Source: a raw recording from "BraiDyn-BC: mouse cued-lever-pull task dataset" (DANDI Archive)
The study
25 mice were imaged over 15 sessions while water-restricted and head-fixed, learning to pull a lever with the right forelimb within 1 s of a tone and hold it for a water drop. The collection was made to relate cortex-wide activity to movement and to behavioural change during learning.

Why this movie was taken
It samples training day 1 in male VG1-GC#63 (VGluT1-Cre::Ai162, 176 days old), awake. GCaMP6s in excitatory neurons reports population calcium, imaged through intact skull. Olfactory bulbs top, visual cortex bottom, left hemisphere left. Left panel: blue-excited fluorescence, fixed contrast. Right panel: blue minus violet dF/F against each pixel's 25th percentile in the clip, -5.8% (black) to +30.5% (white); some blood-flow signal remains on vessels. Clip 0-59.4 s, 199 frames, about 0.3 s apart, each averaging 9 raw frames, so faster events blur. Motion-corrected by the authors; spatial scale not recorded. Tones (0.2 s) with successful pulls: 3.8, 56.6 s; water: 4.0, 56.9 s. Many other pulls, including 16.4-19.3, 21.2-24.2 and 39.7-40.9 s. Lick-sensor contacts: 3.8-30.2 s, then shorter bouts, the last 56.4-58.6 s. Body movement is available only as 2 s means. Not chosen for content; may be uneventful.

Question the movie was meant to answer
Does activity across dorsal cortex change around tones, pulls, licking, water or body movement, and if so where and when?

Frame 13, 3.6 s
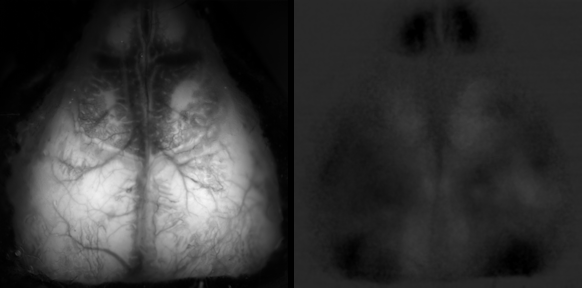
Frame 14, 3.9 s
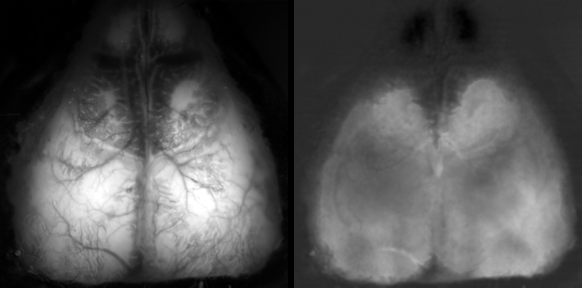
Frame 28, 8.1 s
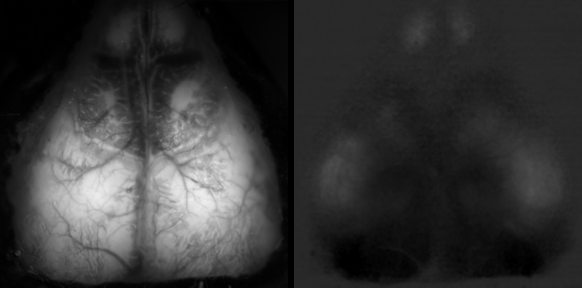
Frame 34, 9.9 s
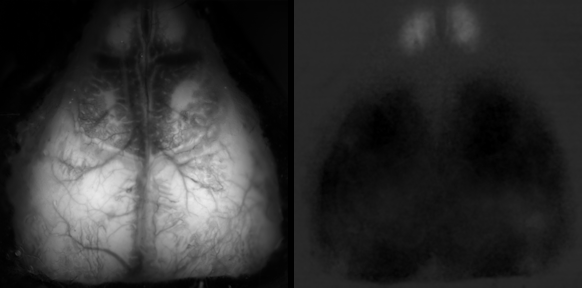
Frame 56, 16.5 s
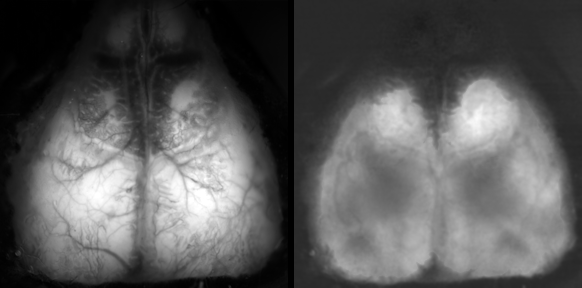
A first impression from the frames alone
The bulbs are often low before and at surge onset, not only late afterwards. Seen: the bulbs are below reference while cortex is about to surge or surging at 3.3-3.9, 18.6, 29.7, 34.2 (mainly left), 47.7 and 55.8-56.1 s, then bright at 19.8-20.1, 25.2, 36.3-37.2, 42.3 and 45.6 s as frontal cortex fades. The notes stress the late peak; the trough before onset is a separate feature and might predict a surge. Exception: at 8.1 s the bulbs were slightly raised before the 8.4 s surge. Established knowledge: bulb projection neurons follow breathing and sniffing and receive cortical and neuromodulatory feedback. Inference: a breathing pause or reduced sniffing before an effort, followed by sniffing or a deep breath, could produce both phases; a slow cycle shared with cortex could too.

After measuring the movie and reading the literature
Smell-centre dips before cortical bursts mostly follow cortex
In a mouse pulling a lever, the smell-processing bulbs were dimmer than usual just before 14 of 16 bursts of brain-surface activity, but in this clip the recent history of the cortex accounts for most of that dip, so it is not shown to be a separate early warning; one later session of the same mouse is an exception.

No breathing, pupil or separate violet recording was available, so the cause of the bulb signal is untested.

The olfactory bulbs are dim before most cortical surges in this mouse. Both bulbs move together (r=0.97), far above background (SD 3.75% v 0.13%), and the reader's low and high frames sit at the 0-20th and 77-97th percentiles of the bulb trace. With automatic detection the bulb is below its median before 14 of 16 surges, though below the displayed reference in only 5, and below average before 15 of 16 pulls. The 8.1 s exception is real.

What does the dip mean? Cortex is at its own low point then (z -1.06), but that alone is not enough: compared with equally low cortex frames without a surge nearby, the bulb is still lower in 13 of 14 surges (p=0.004). Cortical history does account for it. The bulb resembles cortex 0.6-0.9 s earlier in six of six movies (r 0.63-0.83), so it stays raised after a bout and has run down by the next one. A model given only present and past cortex predicts -0.51 of -0.59 at onset, and its residual no longer separates surge from matched frames in this clip (8 of 14 lower, p=0.46). Bulb shifted in time adds about as much to surge prediction as the real bulb (p=0.27).

Evidence the other way should be kept. In one later session of the same mouse (23 d9) the dip exceeds cortical history in 11 of 11 surges (p<0.001). Pooling 56 surges leaves a small residual (p=0.03), mostly from that session. Time since the previous surge and bulb peak does not remove the effect, so the reader's own refutation is not met. In one mouse (777) future cortex predicts the bulb better than past cortex. History matching found partners for only 6 of 16 surges here.

Blood flow is unlikely: violet first seemed to mirror the bulb, but damping of dim pixels explains this, and corrected violet was slightly high at onset. It was reconstructed, not measured. Averaging and baseline choice blur timing and set the zero, but cannot create a bilateral dip.

The dip has the same sign around surges in six of six movies, significant in four, but is not seen before pulls in two other mice, so it is not a fixed preparation.

The source paper reports that bulb activity follows a pupil-like time course around pulls; its Fig. 7 could not be viewed. Whole-bulb calcium rises with sniff bursts in clean air (PMC3610170). My reading, a shared action cycle reaching the bulb late, is about 75% likely for this clip; sniffing as the link is inference.

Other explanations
1. Breathing pause or weak sniffing before effort, then sniffing. For: whole-bulb calcium rises with sniff bursts in clean air in awake mice (PMC3610170); extra dip in 23 d9. Against: no airflow record; no dip beyond cortical history in 5 of 6 movies; absent before pulls in 777 and 738. About 15-20% as a preparatory pause; sniffing as the cause of the later rise is likelier.
2. Active suppression of bulb output at surge onset. For: in main the bulb keeps falling 0.3-0.6 s into the surge (-0.93), and bulb and cortex/frontal derivatives are negative at zero lag (-0.07/-0.19), unlike the other five. Against: lag-model residuals near zero there (-0.06, +0.01). About 5%.
3. Blood flow or violet contamination. Apparent violet first matched the bulb (r 0.91), because dim pixels are damped. De-weighted, violet is +0.66% at onset against bulb -5.5% in main; in the three bright-bulb mice (weight 1) violet SD is 0.47-0.67% against 4.5-8.3%. Violet was reconstructed, so this is not the refutation test the reader named. Under 5% as main cause.
4. Motion, background, clipping, scaling, averaging: background SD 0.13%, bilateral, 6 of 6 same sign. Damping shrinks but cannot create the dip; the 25th-percentile baseline sets zero, which is why only 5/16 are below it. Averaging 9 frames limits lags to about 0.3 s. About 2%.
5. Selection of stills or of low-cortex moments: the dip survives automatic onsets, pull alignment in main and cortex-matched frames (13 of 14), so it is not only selection.

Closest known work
Nearest opened: PMC12307678, same dataset; OB follows a pupil-like, late time course around pulls. Differs: one representative session; no trough or predictive test in passages read.
PMC3610170 (opened): in awake head-restrained mice, mitral/tufted calcium averaged over the whole bulb rises with sniff bursts even in clean air. Same: whole-bulb fluctuations without applied odour. Differs: sniffing measured, no cortex, no lever task.
PMC9298976 (opened in part): rats, bulb and motor-cortex field recordings; forebrain-bundle stimulation raises sniffing and M1 gamma before locomotion. Differs: stimulation, rats, sniffing rises before movement.
PMC7378796 (abstract opening only): respiration locking varies with brain state. PMC4080262 (abstract opening only): cortical feedback to the bulb.
Left as new: the measured 0.6-0.9 s cortex-to-bulb lag and its trough at surge onset in six clips from four mice. No simultaneous wide-field bulb and neocortex study around self-paced actions was found in eight searches, which cover openly licensed papers by title and abstract only.

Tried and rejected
Violet carrying the same trough: appeared so, rejected after finding brightness-dependent damping; the weight is calibrated on cortical edge pixels of the same clips, so it is an estimate.
'The bulb is low only because cortex is low at that instant': rejected by the matched control (13 of 14 in main); replaced by cortical history.
Bulb as an independent surge predictor: not supported by shifted-bulb tests (p 0.27, 0.18, 0.17); the nominal 2dLL 6.9 in three mice treated frames as independent and included a bulb-peak term; the re-run without that term gave 4.0, shift p=0.17.
Active suppression at onset: no residual.
Time since last bulb peak alone does not remove the effect.
Limits: 0.3 s frames, 60 s excerpts, surges defined from cortex, small numbers, several uncorrected tests, three of six movies one mouse.

